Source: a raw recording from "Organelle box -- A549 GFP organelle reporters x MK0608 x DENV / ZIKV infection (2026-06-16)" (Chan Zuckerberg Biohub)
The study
Live A549 human lung adenocarcinoma cells carrying one GFP organelle marker and one mCherry virus reporter are filmed with or without dengue or Zika virus, and with MK-0608 (an inhibitor of viral genome replication) or its solvent DMSO.

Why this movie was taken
It is one of 16 fields of the Zika virus plus DMSO condition with this marker; uninfected and MK-0608 wells are the comparisons. Fields of one well may overlap and are not independent replicates. Top left: GFP-SEC61B (endoplasmic reticulum), maximum projection that may not span the cells' whole depth. Top right: label-free phase, one plane. Bottom left: mCherry pAL17, a ZIKV translocation sensor; from general knowledge, not the record, such sensors are anchored in the ER and enter the nucleus once cut by the viral protease. Bottom right: merge, GFP green, mCherry magenta. Four frames, at 0, 6, 12 and 18 h after the first; filming began a few hours after virus was added (exact time and dose not given). Spinning-disk confocal, 0.353 µm per pixel. Fixed contrast, gamma 0.7; the brightest parts can saturate. Bleaching, drift and focus are uncorrected. Cells can move, divide or detach unseen between frames.
Question the movie was meant to answer (inferred; the record states none): do the distributions of the ER marker and the Zika sensor, and the cells' appearance, change over 18 h in the virus-exposed well without antiviral, and if so when and in which cells?

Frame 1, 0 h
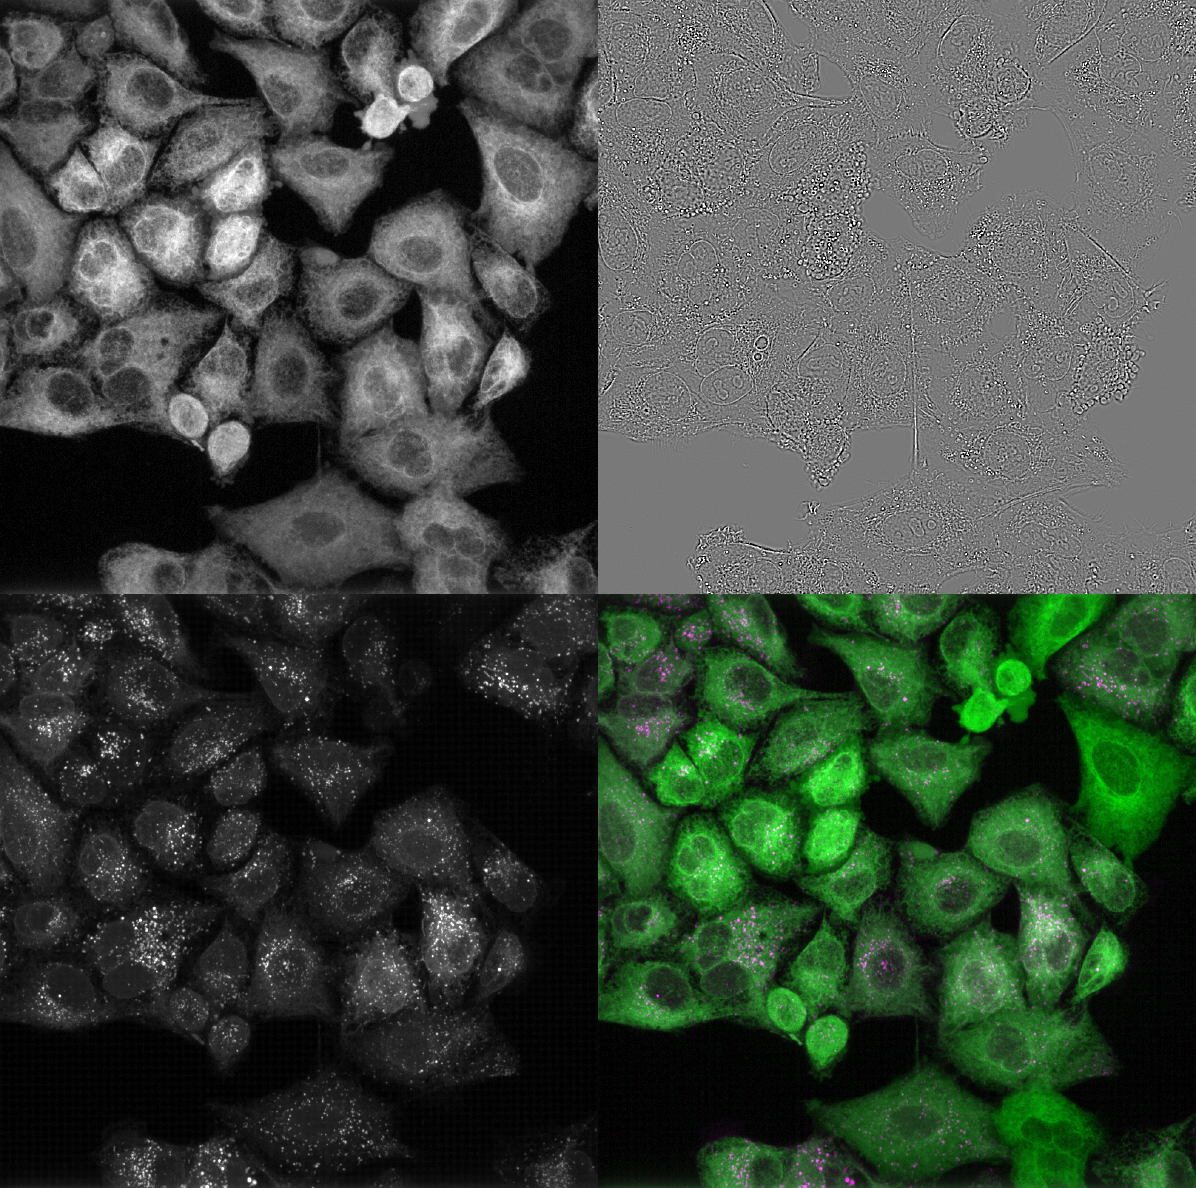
These A549 cells carry their ER as one continuous membrane system: SEC61B, a subunit of the translocon that threads new proteins into the ER, outlines the nuclear envelope and a network that is dense around the nucleus and thins into a lacy periphery. Zika virus depends on this organelle. In other work, its polyprotein is made and cut at ER membranes, which the virus then remodels into replication compartments, often gathered beside the nucleus. The sensor should report the viral protease, since cleavage would free mCherry to enter the nucleus. With only DMSO present, nothing blocks genome replication.

A few hours into exposure, most cells are spread and keep an ordinary ER, with no obvious large juxtanuclear ER mass. The sensor forms a faint cytoplasmic haze and many puncta, often clustered near the nucleus, while no nucleus is clearly filled with it. So protease activity is not yet evident, though that does not show cells are uninfected. The puncta are probably lysosomes holding acid-resistant mCherry, or sensor aggregates. Sensor level varies widely, and a few ER-bright cells have almost none, so they could be infected without reporting it. A few compact, rounded, SEC61B-bright cells may be dividing, loosely attached or dying; this early, they cannot be blamed on virus.

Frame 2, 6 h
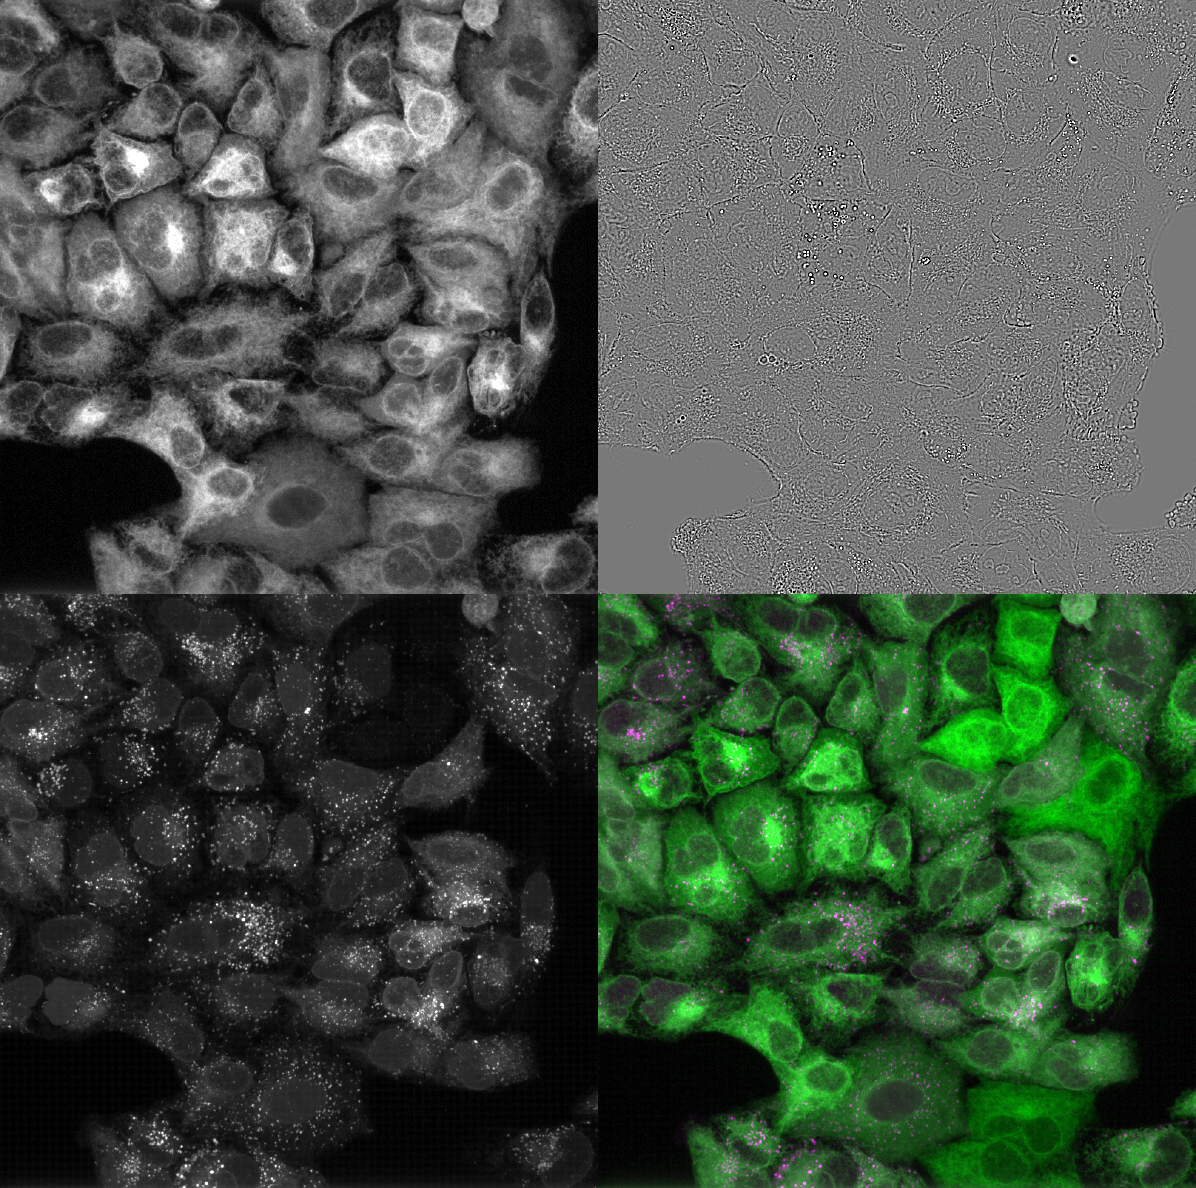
Zika replication has probably taken hold in a subset of cells, because their ER is now being reorganised. In several, SEC61B has gathered into a dense mass against one side of the nucleus, sometimes indenting it, while a thinner network persists around it. Such masses were not obvious at 0 h and fit the perinuclear ER clusters that, in other work, hold Zika proteins and double-stranded RNA (PMC10754076). Crowding alone is a poor explanation, since an uninfected field fills its gaps over these six hours without forming them.

The sensor gives weaker support: some nuclei now hold a faint, even mCherry signal, at most about twice the surrounding cytoplasm, clearest in a cell at the lower-left gap and a spindle-shaped cell at the right edge, both with an ER mass. Uninfected nuclei stay near or below their cytoplasm, so protease has probably begun freeing mCherry. Elsewhere puncta still dominate, so the response is asynchronous.

The sheet has meanwhile closed its upper gap with spread cells, including ER-bright, sensor-poor ones where rounded cells sat. At the lower gap, two spread cells with ordinary ER lie where a rounded pair was. Such cells may have reattached or finished dividing, though identities cannot be traced across six hours. Widespread death is not evident.

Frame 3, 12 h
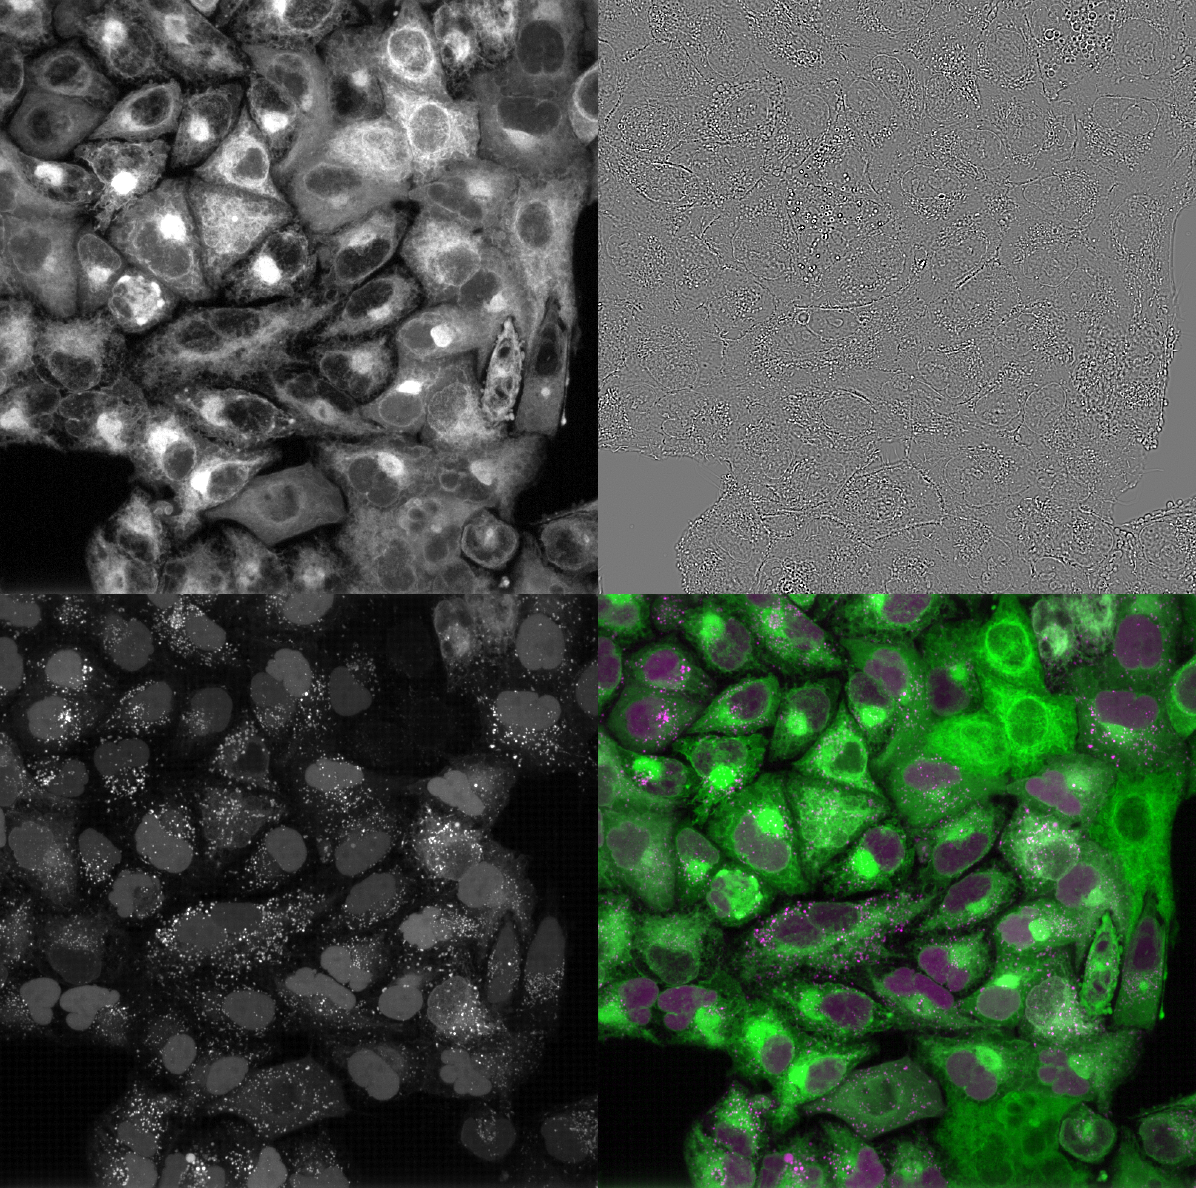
Infection has moved from a minority of cells to most of the sheet. The viral protease is now probably active in the majority, because mCherry evenly fills nuclei that at 6 h were dim, typically about three times above the surrounding cytoplasm, as expected if cleavage frees it from the ER. The remaining puncta do not measure failed cleavage, since uninfected cells carry them too.

The ER has been reorganised in step: SEC61B is packed into compact juxtanuclear masses, the larger ones about 50–75 µm², that indent many nuclei, while the surrounding network often looks thinner. Membrane is probably being drawn into replication compartments. A large cell left of centre with one indented nucleus, probably the one that already had a mass and a faint nuclear signal at 6 h, has about doubled its nuclear mCherry. The pair at the lower gap, spread with ordinary ER at 6 h, now has both masses and filled nuclei. An elongated central cell has faint nuclear sensor without a compact mass, so the two readouts need not keep a fixed order.

A few cells lag or remain uninfected: some are sensor-poor with ordinary ER, and a broad, flat cell in the lower field keeps ordinary ER and cytoplasmic sensor. A shrunken cell at the right edge looks riddled with holes in its ER, but mCherry fills them as one nuclear shape, so they are probably nuclear lobes with ER folded between or over them. A few rounded cells look stressed; most remain attached.

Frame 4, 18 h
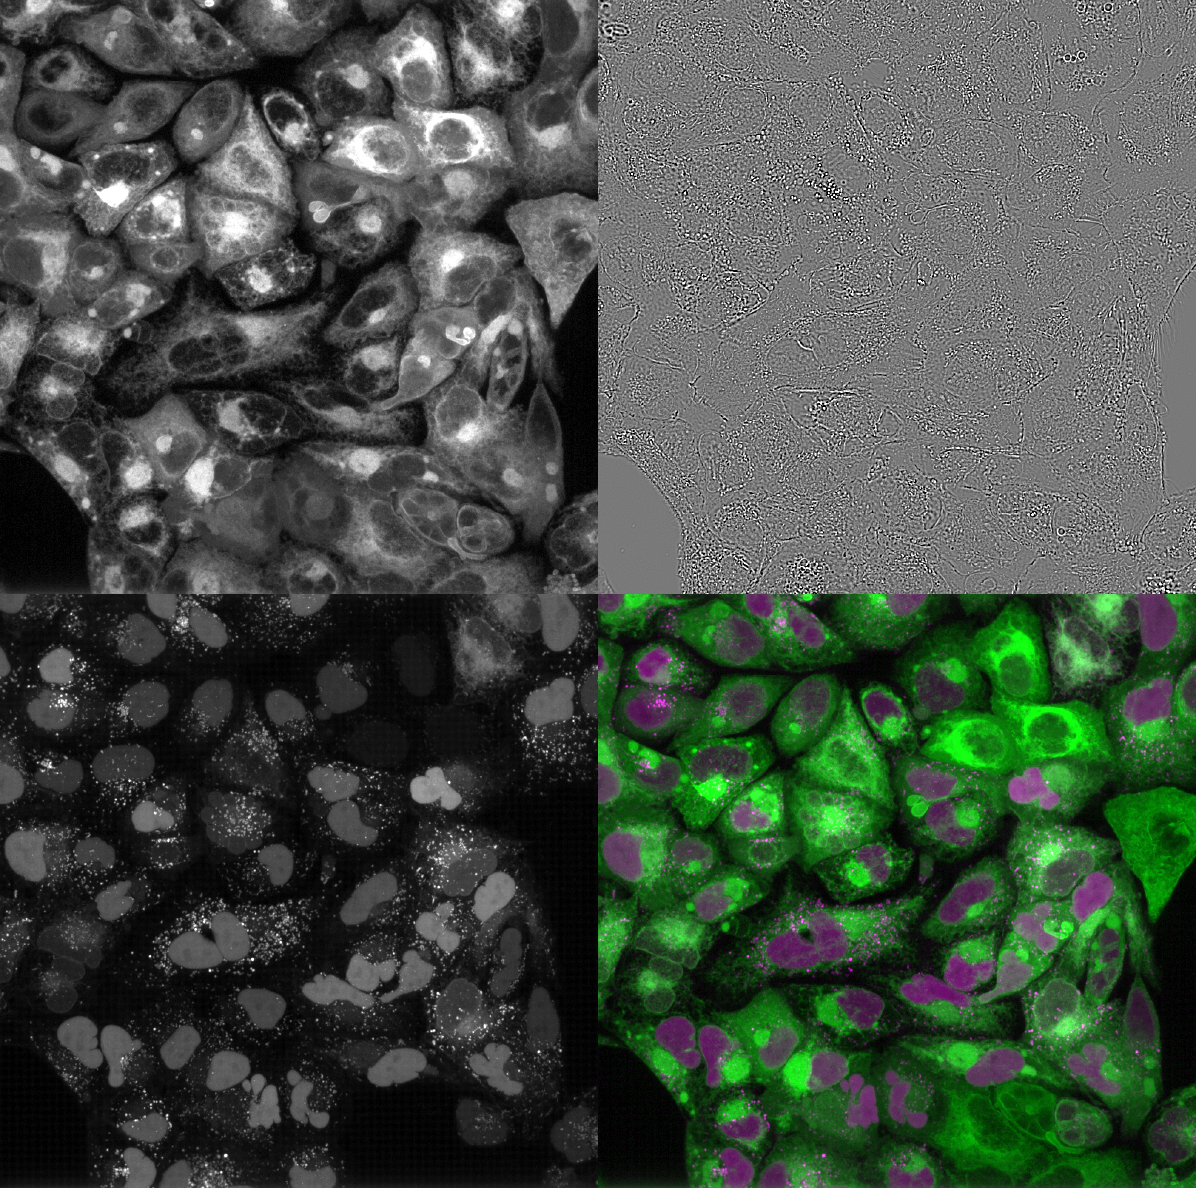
Infection has probably deepened in cells that already reported it, while some of the laggards have begun to remodel their ER. Freed mCherry continues to accumulate: nuclei are typically about a third brighter than at 12 h and stand about five times above the surrounding cytoplasm. More of the filled nuclei look lobed or crescent-shaped. Pressing ER masses could deform them, and abnormal division or early death could do so too; uninfected cells also carry lobed and multiple nuclei, which filled nuclei simply make easier to see.

The ER is changing beyond a single compact mass: some masses look broader, and several cells now hold extra SEC61B-rich globules or rings, perhaps swollen or whorled membrane. The ER-bright, sensor-poor cells at the upper right have drawn SEC61B into thick bands around or beside the nucleus, with faint nuclear mCherry now emerging in at least one; they are probably infected but poorly reported. A network-like sensor signal beside dense ER in another upper-right cell persists from 12 h and suggests incomplete cleavage. The elongated central cell has about doubled its nuclear mCherry with only a loosely brighter ER patch, reinforcing that the readouts can separate.

A triangular, sensor-poor cell at the right margin keeps an ordinary ER. Most cells remain attached, so by 18 h remodelling outpaces overt cell loss. Comparison fields support the virus as cause: uninfected cells show neither change by 18 h, while infected cells under MK-0608 show both, but later and in fewer cells.

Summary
Zika virus builds its replication machinery from the host ER, so the ER marker and the protease sensor report two sides of one infection. At 0 h, SEC61B outlines nuclear envelopes and an ordinary ER network, while the sensor is cytoplasmic haze and puncta. By 6 h, several cells have gathered ER into a mass beside the nucleus and some nuclei hold faint mCherry, so replication has probably begun there. By 12 h, most sensor-expressing cells show nuclear mCherry, about three times the surrounding cytoplasm, which fits viral protease freeing it from the ER, and many have compact masses pressing into the nucleus. By 18 h, nuclei are brighter still, and some cells have broader masses or extra SEC61B-rich globules and rings. A minority lag, report poorly or escape infection. The sheet fills much of its gaps and stays largely attached, so cells reorganise well before any widespread loss. Comparison fields make virus the likely cause: uninfected cells develop neither change, and MK-0608 delays and thins out both without abolishing them.

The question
Largely answered. Both distributions clearly change. ER masses appear in a subset by 6 h and are widespread at 12 h; nuclear sensor is faint at 6 h, present in most sensor-expressing cells at 12 h, and stronger at 18 h. Another field of the same well follows the same course. Two uninfected fields, one with DMSO and one with MK-0608, gain neither juxtanuclear masses nor filled nuclei by 18 h. Two infected MK-0608 fields have at most scattered affected cells at 12 h and more at 18 h, still fewer masses than here, so the changes depend on virus and are probably driven by genome replication that the drug slows. These are a few fields from single wells, not independent replicates. Cell appearance changes less: nuclei are indented and a few cells shrink or round up, while phase shows no mass detachment. Six-hour gaps prevent exact onset times and secure tracking, and sensor-poor cells are hard to score.

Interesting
1. The two readouts separate. The elongated central cell gains nuclear mCherry with only a loose ER patch, while an upper-right cell with dense ER keeps its sensor mostly on a cytoplasmic network at 12 and 18 h. Protease activity and membrane remodelling may be partly independent, or sensor level and cleavage may vary. Moderately sure. Test: film more often, then stain NS3 and double-stranded RNA in the same cells.

2. MK-0608 delays the response rather than preventing it: at 18 h treated cells resemble an earlier stage of this well. The drug may only partly block replication, or protease made from incoming genomes may slowly build up. Sure of the delay in these fields, unsure of cause. Test: measure viral RNA over time across drug doses.

3. Several filled nuclei are multilobed, especially at 18 h. ER masses may press some into crescents, but uninfected cells also have lobed and multiple nuclei, so lobing alone is not a sign of infection. Apparent vacuoles in a shrunken right-edge cell, and some ringed compartments in a rounded lower-right cell at 18 h, contain mCherry in a nuclear outline and are probably lobes wrapped by ER; a neighbouring sensor-poor cell cannot be judged this way. Moderately sure. Test: a chromatin and lamin marker with z-stacks, counting lobes in infected and uninfected wells.

